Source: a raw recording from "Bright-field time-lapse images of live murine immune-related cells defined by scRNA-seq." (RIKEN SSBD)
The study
The depositors filmed single live mouse cells, then isolated each with an automated cell picker and profiled it by single-cell RNA sequencing, which gave its type. One set covers three cell lines (T cell, leukemia, hematopoietic progenitor), the other primary blood mononuclear cells (CD4+ T, CD8+ T and B cells).

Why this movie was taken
It is one of many recordings in a collection pairing label-free images with sequencing-defined cell types; it was not chosen for a particular event and may be uneventful. This cell was assigned to the hematopoietic progenitor line; the three lines were apparently imaged as a mixture (inferred from the file name). Greyscale bright field, one focal plane, Nikon Ti2-E, 20x objective; brightness is optical contrast and depends on focus, not a reporter. 30 frames, 1 min apart, 0 to 29 min. The field is a 32 x 32 µm crop, enlarged 4x to 0.08 µm per pixel, with fixed contrast and no frames dropped or averaged. The crop appears to be re-centred on the cell in each frame (inferred), so travel cannot be measured. No treatment or control is recorded; medium, temperature and substrate are unknown.

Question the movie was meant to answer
No specific question is stated; what do this cell's shape, outline and internal texture look like over 29 min, and do they change?

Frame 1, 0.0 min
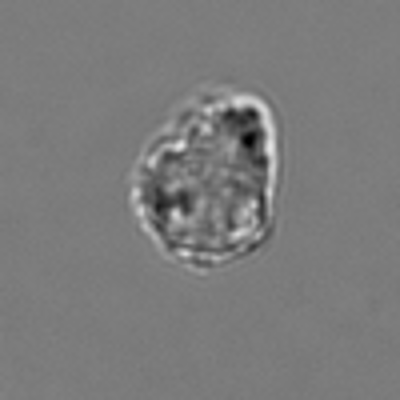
A hematopoietic progenitor is a proliferating blood precursor with a large nucleus in a modest rim of cytoplasm, bounded by a membrane resting on a thin actomyosin cortex. In such cells generally, cortical tension pulls the cell toward a sphere, while local actin polymerisation pushes out thin lamellae and local weakening of the cortex lets pressure drive out blebs. Outline and texture therefore report the balance between cortex and protrusion, and the movement of organelles. The recording asks how these vary over half an hour in one undisturbed cell later typed by its transcriptome.

At the start, this progenitor is not a relaxed sphere. It measures about 11 by 15 µm and is asymmetric, with one flank smooth and tautly curved into a blunt shoulder, and the opposite flank notched, with faint low-contrast folds or lamellae lying outside the sharper cell edge. A thin, double-contoured margin also runs along the broad end. This suggests an active cortex with ruffles or shallow blebs, and probably some polarity, though one frame cannot show which end leads. The continuous margin argues against gross rupture. Dark and bright granules near the periphery are probably vesicles, mitochondria or lipid droplets, partly set by focus; no nuclear boundary can be drawn confidently, nor is there a cleavage furrow.

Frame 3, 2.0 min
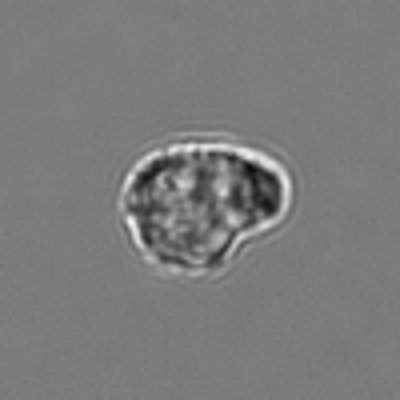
The progenitor is remodelling its cortex within a minute or two, behaving like an amoeboid cell rather than a passive round one. By 1 min the notched flank has filled out into a taut edge, and the blunt shoulder has become a hooked lobe above a sharp indentation, while the opposite end is narrow and folded. By 2 min that folded end has drawn in and the lobe has broadened, so the long axis has swung from end-to-end toward the lobe, leaving a cell about 14 by 10 µm.

Probably actomyosin contraction at the folded end pushes cytoplasm into the lobe, where actin assembly or a weakened cortex lets it advance. The lobe outlasts the expansion phase of a typical bleb, favouring a sustained pseudopod-like protrusion, but minute sampling cannot exclude successive blebs. Against the stationary background the cell shifted about 5 and then 3 µm, toward the folded end rather than the lobe, so the lobe is not leading the cell anywhere; slow drift could explain so small a shift. Cell rotation could contribute to the axis change. The shifting granules fit cytoplasmic flow, though focus also affects them.

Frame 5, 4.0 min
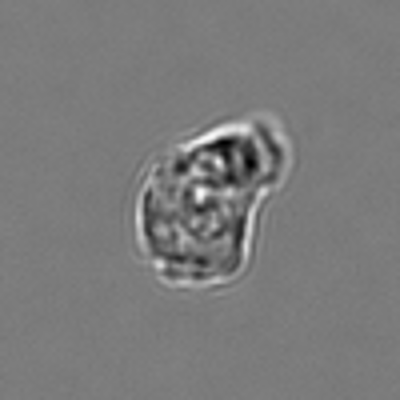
The progenitor keeps redirecting its protrusive activity, so the lobe was not one steadily growing pseudopod, as I favoured earlier. By 3 min that lobe has drawn down to a small knob and the cell is roughly triangular, with a new blunt corner on the formerly indented side. By 4 min the knob's side carries a broad lobe again, set off by a waist, and the cell is about 15 by 10 µm, with a squared-off opposite end.

The new lobe bears a thin cap lying nearly 2 µm beyond an inner arc. That resembles a bleb lifting off an older cortex, which would support successive pressure-driven protrusions at a persistent weak site; a lamella at another height would look similar. Contraction of the waist or the far end probably supplies the pressure. The cell shifts by only about 5 and 4 µm in these two minutes, obliquely away from the lobe, so the protrusions reshape it without pulling it along. The waist is one-sided and passes no visible furrow across the cell, which argues against division. Tumbling could still account for part of the change.

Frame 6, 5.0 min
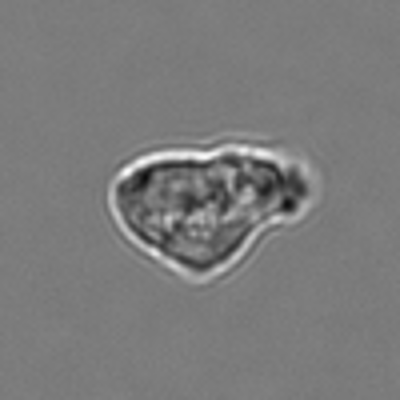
The progenitor has stretched along a new axis while keeping its specialised end, so it looks more consistently polarised than the successive-bleb reading implied. It is now about 16 by 10 µm. The squared, folded end has been smoothed away, leaving a single blunt corner mid-flank, and a smooth, rounded shoulder has pushed out opposite the lobe. Contraction along the old base probably drove cytoplasm sideways into this shoulder, although rotation could produce part of the change.

The lobe's cap has become a soft-edged knob, still set off from the body by an inner dark arc and now containing a dense granule. A young bleb is typically organelle-poor, so the granule suggests that cytoplasm has entered the knob or that it is being compacted during retraction. Alternatively, the knob could be a uropod-like rear with the smooth shoulder as the front, but the cell moved only about 1 µm in this minute, so no end is leading it. Its blurred edge probably means it lies at another height. The finer, redistributed interior texture fits cytoplasmic flow, but focus also contributes.

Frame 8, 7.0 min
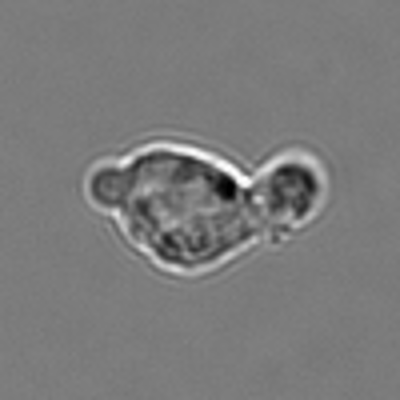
The progenitor is now blebbing at both ends, so cortical tension is probably high and pressure is escaping wherever membrane–cortex attachment or cortical strength is weakest. By 6 min the specialised end carried a round knob about 3–4 µm wide. By 7 min the broad corner beside it had drawn in, and the knob was a granular lobe nearly 5 µm across. The neck is now narrowed from both sides, probably as contraction there forces organelle-bearing cytoplasm into the lobe.

At the opposite end, a smooth 3 µm bulge arose within the last minute. Its pale, uniform interior and narrow base fit a young bleb, probably filled mainly with cytosol. Bulges at both poles weaken my front-and-uropod reading. Tiny granules beneath the neck may be retraction folds or shed vesicles.

Dividing cells can bleb at their poles, but this off-centre neck and very unequal lobes do not establish cytokinesis. Early apoptosis or stress also remains possible, though the body has not visibly shrunk or fragmented.

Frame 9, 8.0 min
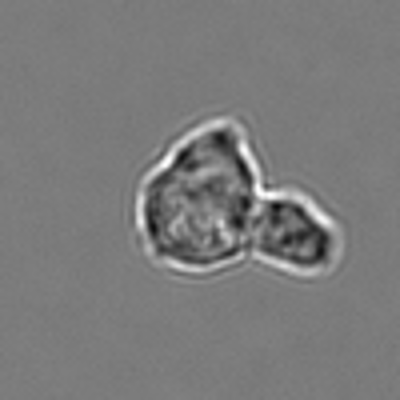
The progenitor has resorbed its small bleb but kept and lengthened the lobe, so these were probably two different kinds of protrusion. The bulge at the far pole appeared and vanished between successive minutes, as expected when a bleb rebuilds its actin cortex and myosin pulls it back, although it could have rotated out of view. The lobe is now about 6–7 by 5 µm, blunt-ended and full of granules, so organelle-bearing cytoplasm fills it, favouring a sustained protrusion or uropod-like extension.

The neck remains near 5 µm wide, with indentations on both sides. It looks like a standing contractile constriction, and its failure to narrow gives no support to cytokinesis. The body has shortened along the old axis and pushed a blunt corner out beside the neck, probably by cortical contraction redirecting cytoplasm, with some tumbling. The blebbing at both poles was therefore brief, and I weighed it too heavily against lasting polarity. The bleb's recovery and the intact margin also argue against advancing apoptosis.

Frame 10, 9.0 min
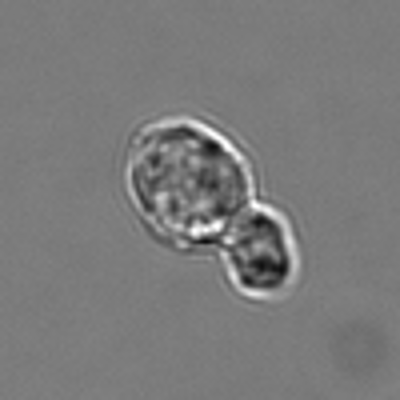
The progenitor has relaxed its body into a smooth oval while keeping the lobe almost unchanged, so remodelling is now concentrated in the body cortex. The blunt corner beside the neck has gone, leaving a body about 10 by 9 µm, probably as tension evened out around it. The lobe, still about 6 by 5 µm and granular, has swung by roughly 30° and now lies nearly in line with the body. Either it pivoted at the neck or the whole cell turned. Its persistence favours a sustained, organelle-filled protrusion over a bleb. Yet the cell shifted about 7–8 µm in this minute with the lobe foremost, which does not suit a trailing uropod; either the lobe leads, or the cell is being carried whichever way it points.

The neck remains near 5 µm wide, so the constriction is still not closing. A curved boundary now continues the body's contour across it. This could be the edge of a large nucleus held back from the lobe, an internal cortical fold, or overlapping membranes; a small attached cell is not excluded. Bright granules and a thin outer margin beside the notch probably mark folded membrane or vesicles gathered there, though a focus shift could enhance both.

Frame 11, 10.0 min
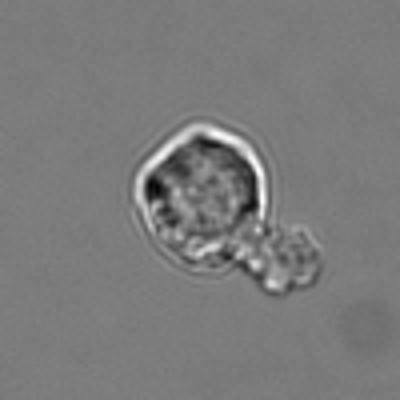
The progenitor's lobe has abruptly lost its taut shape, while the body has filled out and pushed up two blunt corners on the side away from it. Within a minute the smooth, strongly outlined lobe became a crumpled, knobby appendage about 5–6 µm long, with weak edges and small granules. Probably part of its cytoplasm was drawn back into the body, which is now slightly larger at about 11 by 10 µm, leaving excess membrane folded over a thinner remnant. The body edge keeps its contrast while the lobe's almost vanishes, so the change is local to the lobe rather than a focus shift of the whole cell; tilting of the lobe alone, or local damage to it, could still weaken its outline. A wrinkled, granular tail would suit a retracting uropod, but the cell moved only about 2 µm in this minute, so nothing shows the lobe being dragged in behind an advancing front.

A round, paler region about 6–7 µm across now sits inside the body, with dark material in the corners and granules toward the neck. It is probably the nucleus displacing organelles to the periphery, favouring a nuclear edge for the earlier curved boundary. The body's intact margin argues against whole-cell lysis. The lobe's collapse without a closing neck further weakens cytokinesis.

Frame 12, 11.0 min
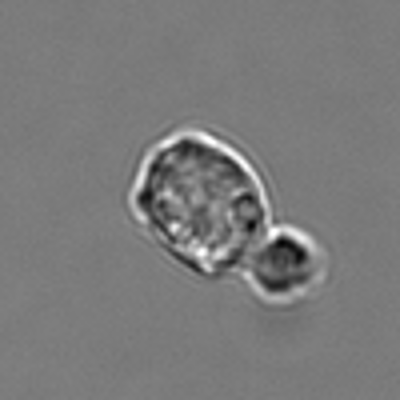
The progenitor has re-formed a rounded, taut lobe within a minute, so the crumpling was reversible, and my reading of a retracting tail or local damage now looks wrong. The appendage is a sharply outlined knob about 5–6 µm across. Body contraction probably pushed cytoplasm back through the neck, stretching the folded membrane smooth: the body has lost its corners and narrowed to an oval of about 12 by 9 µm. However, the lobe's new bright rim and dark interior would also fit a tilt to another height, so real refilling and a change of focus cannot be separated. The cell was again displaced about 7–8 µm with the lobe roughly foremost, which also does not suit a tail trailing behind a front.

The neck is still about 4–5 µm wide, which keeps this a standing constriction rather than a closing furrow, although a small attached cell remains possible. A ring about 2 µm wide now lies in the body beside the neck, perhaps a vacuole, macropinosome or membrane fold. The pale central region is less distinct, making my nuclear assignment less secure.

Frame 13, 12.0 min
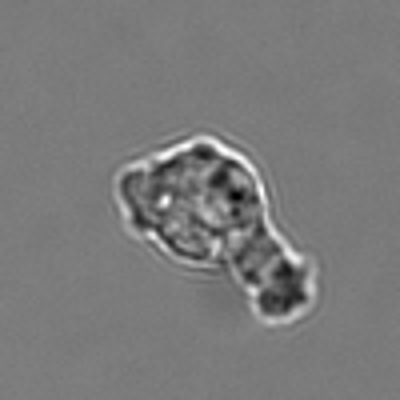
The progenitor has opened the junction between body and lobe, turning the rounded knob into a thick, granular extension about 7 µm long and bringing its full length to roughly 19 µm. The notch on one side of the neck has flattened into a nearly straight margin, and granular cytoplasm now fills a short column leading to a dark, knobby tip. Probably contraction at the neck relaxed and body contents moved outward, though tilting the lobe into the focal plane would also lengthen it. This continuous outline makes a separate attached cell less likely, and a widening junction argues further against cytokinesis.

Opposite the lobe, the body has pushed out a blunt cap about 2 µm deep, partly set off by an inner dark line, like a shallow bleb. The ring near the neck has given way to a larger rounded area with dense granules, so a stable vacuole now looks less likely. An inner arc still separates body from extension, consistent with a nucleus held back, but not proof of it.

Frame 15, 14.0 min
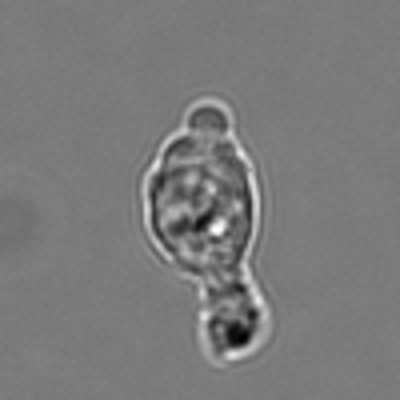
The progenitor first tightened into a near-sphere, then released pressure at the pole opposite its lobe. At 13 min the blunt cap and corners were gone, and the body was smooth and about 11 µm across. By 14 min it had narrowed to about 9 µm and thrown out a round bulge 3–4 µm wide, bringing the cell's full length to about 20 µm. The bulge's uniform, granule-free interior and narrow base fit a young bleb, probably inflated with cytosol as cortical contraction squeezed the body. The arc beneath it may be older cortex or the nuclear edge.

A similar bleb arose opposite the lobe at 7 min, so the cell repeatedly gives way at the pole facing its lobe. That pole is not a leading edge, however: the cell was displaced nearly 12 µm in the last minute, roughly at right angles to the new bleb. Its stable geometry therefore does not match its direction of travel, which hints that medium flow or other drift carries it.

The neck narrowed again to about 4 µm, so the opening at 12 min was transient, or partly tilt. This is no tighter than before and gives little support to cytokinesis. The lobe remains granular and about 7 µm long, consistent with retained organelles.

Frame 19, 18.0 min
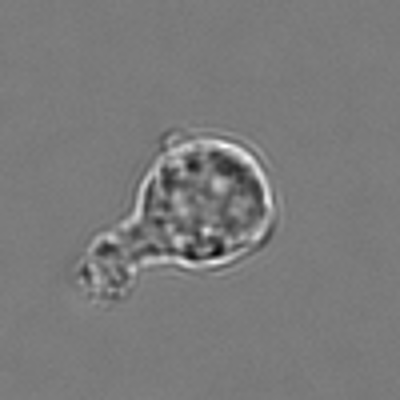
The progenitor keeps its tail-like lobe but repeatedly reshapes it, while the opposite pole resorbs its bleb. The bleb was gone by 15 min, leaving a thin fin nearby, possibly collapsed membrane or a small lamella. At 16 min the tail had two waists, one at the body and one about 4 µm further out; by 17 min both had smoothed into a tapering extension about 8 µm long. My "standing constriction" at the neck therefore looks wrong: contraction probably shifts along the tail and relaxes, further evidence against a cytokinetic furrow.

The cell is now displaced 7–15 µm each minute on a nearly straight course, while its tail swings by about 65° relative to that course. For most of this time the tail points sideways, so the cell is neither led nor trailed by it. A heading that ignores the cell's own axis suggests passive transport by the medium, though crawling is not excluded.

At 17 min an inner arc bounded a rounded region about 8 µm across, with cytoplasm between it and the flank continuing into the tail, favouring a nucleus retained in the body. By 18 min the body is rounder, about 10.5 µm, and the tail is shorter and frayed at its tip, probably deflating as cytoplasm returns. This resembles the reversible crumpling at 10 min, though tilt could contribute and membrane shedding is possible.

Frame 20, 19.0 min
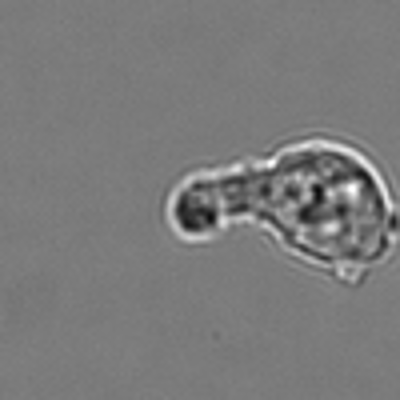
The progenitor has refilled and straightened its tail within a minute, so the fraying at 18 min was again reversible, which makes shedding of the whole tip unlikely. The tail is now a smooth, blunt cylinder about 8 µm long and 4 µm wide. The body has tapered into it, with granules lining up through an open neck, so body contraction probably pushed cytoplasm outward and pulled the slack membrane taut. A thin band and a notch set off the dark, granular tip, perhaps a new local constriction or fold, although some tilt would also darken it. A continuous shaft behind the tip still argues against cytokinesis.

A ragged, 2 µm fold now sits on the body flank away from the tail, probably a ruffle or collapsed bleb.

The cell was displaced about 15 µm in this minute, the same rate and nearly the same course as in the two minutes before. The tail has swung round further and now points partly backward along the path. That would suit a trailing uropod, but the tail has turned while the course has hardly changed, so alignment may be incidental. Material at the crop edge may be another cell.

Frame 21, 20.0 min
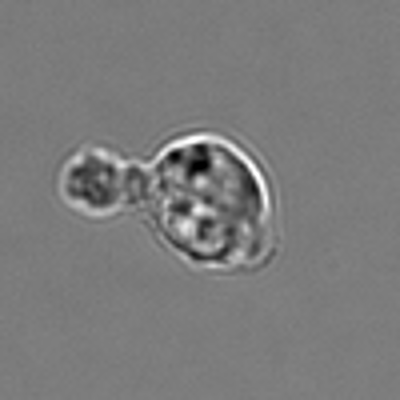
The progenitor has pinched its smooth tail into beads, probably because actomyosin tightened in bands along the shaft while the body rounded up. The band behind the tip at 19 min has become a waist, leaving a granular knob about 5 µm across and a short bead about 2 µm long, with a second waist at the body. This repeats the two-waisted tail of 16 min, which later smoothed out, supporting shifting, reversible contraction. The waists are now about 3 µm wide, narrower than most earlier necks but still open, so the movie still gives no evidence of scission or cytokinesis.

On the body flank away from the tail, a pale, thin-edged bulge about 2–3 µm wide now lies near where the ragged fold was, perhaps a bleb reinflating that slack membrane or a thin lamella.

The surroundings of the body are empty, so the edge material I suggested might be another cell was more likely this cell's own protrusion or debris. The cell went on moving by about 12 µm on the same course, with the tail now mostly behind it.

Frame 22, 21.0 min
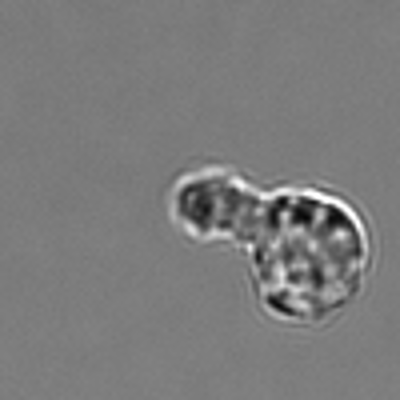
The progenitor has released the constrictions that beaded its tail and merged the two beads into one stout, granular extension, about 7 µm long and 4–5 µm wide. The outer waist has almost gone and the junction with the body has reopened to about 4 µm, probably as contractile bands relaxed and cytoplasm evened out. Another smoothing of a waisted tail supports shifting, reversible contraction and again argues against scission.

The body, now about 9 by 10 µm, has drawn in its pale flank bulge, leaving a blunt end with an inner dark line near one corner. That fits a bleb retracting or flattening into a shallow cap, though rotation could hide it. The tail now leaves one side of the body almost at an angle, so the cell has bent or turned at the junction.

The cell was displaced about 14 µm, body-first, with the tail behind. This fits a trailing uropod in this minute, but the course is little different from when the tail pointed sideways, so being carried by the medium fits as well.

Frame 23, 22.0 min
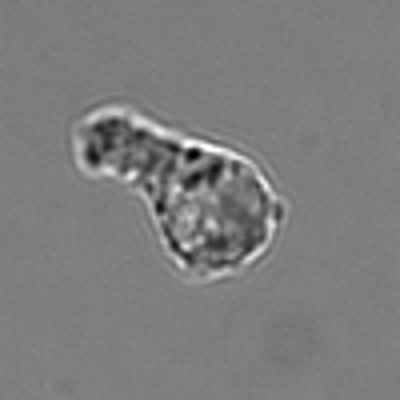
The progenitor has let the waist between body and tail relax into an open funnel, so the two now share one tapering outline. The junction has widened to about 5 µm and the notch on one flank has become a nearly straight margin, as at 12 min. Contractile tension there has probably fallen, letting cytoplasm even out; the tail, still about 7–8 µm long, shows no sign of emptying. This again argues against scission.

The body has rounded to about 10 µm, replacing its blunt end with a smooth contour and only a thin pale rim, so the shallow cap has mostly flattened. A bump about 1 µm high has appeared on the flank away from the tail, probably a tiny bleb or membrane fold.

Dark granules now cluster at the tail's base, while a smoother, paler region fills much of the body beyond them. That fits a nucleus in the body with organelles between it and a uropod-like tail, although focus could also alter this texture.

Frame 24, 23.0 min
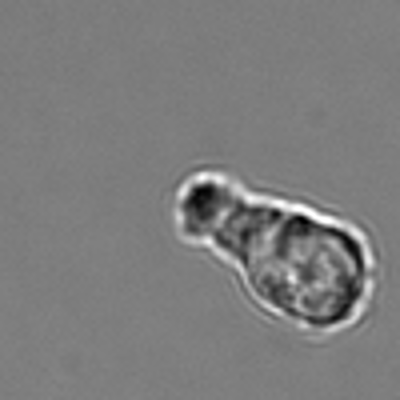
The progenitor has tightened a new waist just behind its tail tip while leaving the tail's base open. Contraction has probably shifted outward along the tail, as it seemed to at 16 and 20 min. The tip is now a knob about 5 µm across, and the shaft behind it has merged into a cone that widens smoothly into the body. The waist is still roughly 4 µm wide and sits in the tail, so it again fits a shifting contractile band better than scission.

The body has narrowed to about 9 µm and absorbed its small flank bump, while total length stays near 18 µm; contents were therefore probably redistributed rather than lost. A dark inner arc now bounds a rounded region at the broad end, consistent with a nucleus kept ahead of the granular cone. The knob's dark interior may be packed organelles, though tilt would also darken it.

The cell moved about 10 µm with the tail almost directly behind it, the posture expected of a trailing uropod. Its course has stayed nearly constant for several minutes while the tail swung round into line, however, so the tail may be streaming behind a carried cell rather than marking the rear of a crawling one.

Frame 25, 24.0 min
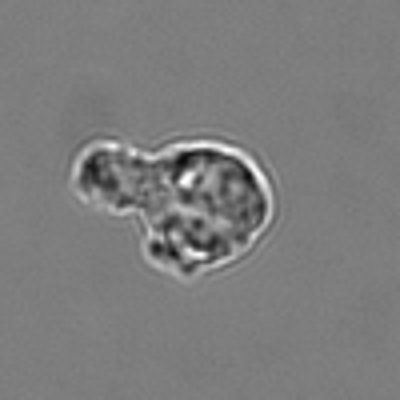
The progenitor has shortened and broadened, releasing the waist behind its tail tip while folding the body flank beside the tail's base. Total length has fallen from about 18 to 16 µm and the body has widened to about 10–11 µm, so tail cytoplasm probably flowed back as the outer contractile band relaxed. The tail is now a stout, granular stub about 6 by 5 µm, another waisted tail to smooth out without scission.

On one flank, the open cone has become a sharp notch beside a granular corner ending in a point about 1 µm high. Local contraction probably gathered slack membrane there; a bright crescent just inside could be a fold or a fluid-filled vacuole, though focus could enhance it. Turning of the cell could also expose this corner. The dark arc at the broad end is fainter, so the nuclear boundary is again uncertain.

The cell was still displaced, by about 15 µm on the same course and body-first, even though it changed shape markedly. Its transport is steady rather than pulsed with each tail contraction, which gives no support to tail squeezing as the motor.

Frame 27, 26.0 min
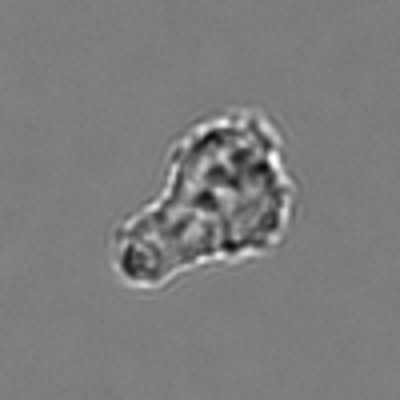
The progenitor has gone through another cycle of slackening and refilling its tail, this time also loosening its body cortex. At 25 min the tail was a weakly outlined, crumpled knob about 5 µm across on a 3–4 µm neck, while the body was angular and about 11 µm tall, so cytoplasm had probably been drawn back, as at 10 and 18 min. By 26 min the neck has opened into a smooth funnel and the cell is again about 17 µm long, consistent with renewed outflow and again with no scission. Tilt could contribute to both changes.

The body's broad end is now scalloped with small corners, probably folds or shallow ruffles left as cortical tension became uneven. Coarse dark patches fill the interior, leaving no clear nuclear edge. A ring about 3 µm wide in the tail tip may be a vacuole or a fold. The tail has swung back by roughly 25° in the last minute, by bending or whole-cell turning.

The cell was displaced about 14 and then 9 µm on an unchanged course, while the tail turned away from the rear of the path toward its side. A uropod would be expected to stay behind, so this favours passive transport over tail-trailing migration.

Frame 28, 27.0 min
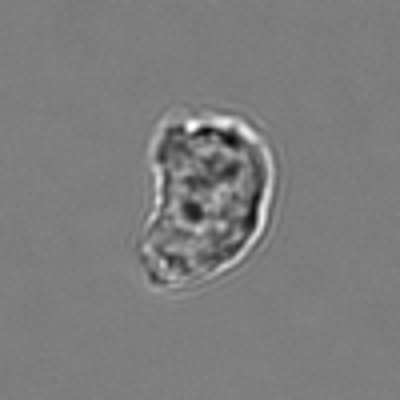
The progenitor has drawn most of its tail into the body, going further than in earlier slackening cycles and briefly becoming bean-shaped. Its length has fallen from about 17 to 15 µm in a minute. One flank is now a single smooth, convex curve from the broad end to the tail tip, while the other is only shallowly concave. Cytoplasm probably flowed back through the open neck. This makes the tail look like a reversible extension of the same cell and again argues against scission, although tilting could also foreshorten it.

The scalloped corners at the broad end have mostly smoothed out, probably as returning cytoplasm stretched slack cortex. A weakly outlined corner remains on the concave side, perhaps a shallow bleb or lamella. The tail remnant is blunt and frayed, consistent with excess membrane left after emptying. The ring in its tip is gone, making a transient fold more likely than a stable vacuole, though focus matters. A dark body about 1.5–2 µm across near mid-cell cannot be identified. The cell still moved about 12 µm, so its displacement does not depend on having an extended tail.

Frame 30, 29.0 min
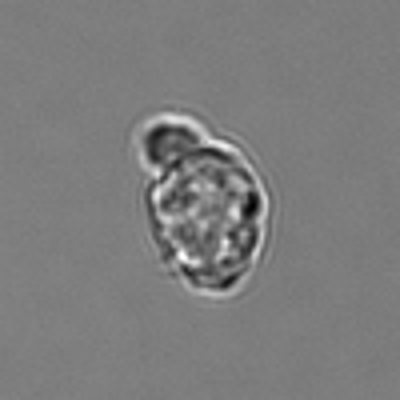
The progenitor ends the movie by absorbing its old tail and protruding elsewhere. By 28 min the frayed remnant had vanished into a rounded body about 10 µm across, while a granular stub stood where the weak corner of the concave flank had been. By 29 min this had become a smooth lobe about 4–5 µm wide, and the body had narrowed to about 9 by 12 µm. Squeezing by the cortex probably inflated the lobe. A dark arc across its base and its fairly uniform interior fit a bleb over older cortex, though tilt could darken it.

The new site suggests that the tail was not a permanently fixed uropod. A cell flip could instead have carried the same tail there, but that would need a turn of about 100° in one minute, when the tail had never swung more than about 40° in a minute before. The new lobe lies toward the rear of a course along which the cell was still carried 11–13 µm per minute. Loose granules on the opposite flank may be folded membrane. Over 29 min the cell repeatedly remodels without visible division, fragmentation or lasting shrinkage, consistent with a live, contractile progenitor.

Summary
This hematopoietic progenitor behaves as a pressurised, contractile cell whose cortex is continually rebuilt. In such cells generally, actomyosin tension squeezes the cytoplasm, which escapes where the cortex weakens or actin pushes outward. From 0 to 5 min the cell shifted from a notched oval through changing lobes and corners. By 7–8 min one lobe had become a granular, necked extension, and it persisted, with changing shape, until about 27 min. This tail crumpled and refilled (10–12, 18–19, 25–26 min), and waists formed along it and relaxed (16–17, 20–22, 23–24 min), probably as contraction shifted and cytoplasm moved in and out. Smooth bulges resembling blebs rose opposite it at 7 and 14 min and were gone a minute later. The tail was largely absorbed at 27–28 min, and a smoother lobe stood at an apparently new site by 29 min.

The cell also travelled. Against the stationary background it moved about 3.5 µm/min until 8 min, about 5 µm/min until 13 min and about 12 µm/min thereafter, along an almost straight course. Its tail meanwhile swung from the front of that course (8–12 min) to the side (14–18 min) and to the rear (20–24 min). Such indifference to the cell's axis suggests passive carriage, though crawling is not excluded. Mechanisms are inferred from shape, and tumbling or tilt may explain some changes.

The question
The movie answers the question clearly for outline and only partly for texture. The progenitor is seldom round. It goes from a compact, notched oval (0 min) to a body with a necked lobe (8 min), a body with a tail and an opposite bleb (14 min), a tapering funnel (22 min) and an oval with a new lobe (29 min). Its length ranges from about 13 µm (3 min) to about 20 µm (14 min, bleb included), and it changes visibly nearly every minute, while its projected area shows no lasting loss. The interior stays granular and its pattern keeps shifting, but one focal plane cannot separate organelle movement from focus or rotation, and the nucleus is never certain. No division or fragmentation is seen. Travel can be measured, but not its cause. Three other recordings of this line also show cells carrying a lobe or tail, whereas two leukemia cells show spikes or ruffles instead; so few cells cannot define a line.

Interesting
1. The progenitor keeps a granular tail for about 20 min, with brief blebs at the opposite pole (7, 14 min). Cultured human CD34+ progenitors can form a leading edge and a uropod (PMC2794375), and this asymmetry could be similar. Confidence is moderate for lasting asymmetry and low for a working uropod, since the tail led, flanked and then trailed the path, and the final lobe appears elsewhere. A second progenitor on the same plate sped up along a similar heading, which supports a shared flow or drift. Whole-field tracking with inert beads, plus CD44 or phospho-ERM imaging, would test it.

2. The tail forms waists that relax without scission (16–17, 20–22, 23–24 min), narrowing to about 3 µm at most. This could reflect shifting actomyosin bands that pump cytoplasm. Confidence is high that the waists reverse, low on mechanism. Live myosin imaging in 3D at a few seconds per frame, with and without ROCK or myosin inhibition, would test it.

3. Smooth bulges contrast with the granular tail, suggesting two kinds of protrusion, pressure-driven blebs and organelle-filled extensions. The bulges' loss within a minute fits bleb retraction, which takes 1–2 min in other cells (PMC4632591). Confidence is moderate. Membrane, F-actin and mitochondrial labels would show whether the bulges begin without cortex or organelles, and viability dyes would check for stress. Comparing many typed cells would show whether either kind marks progenitors.

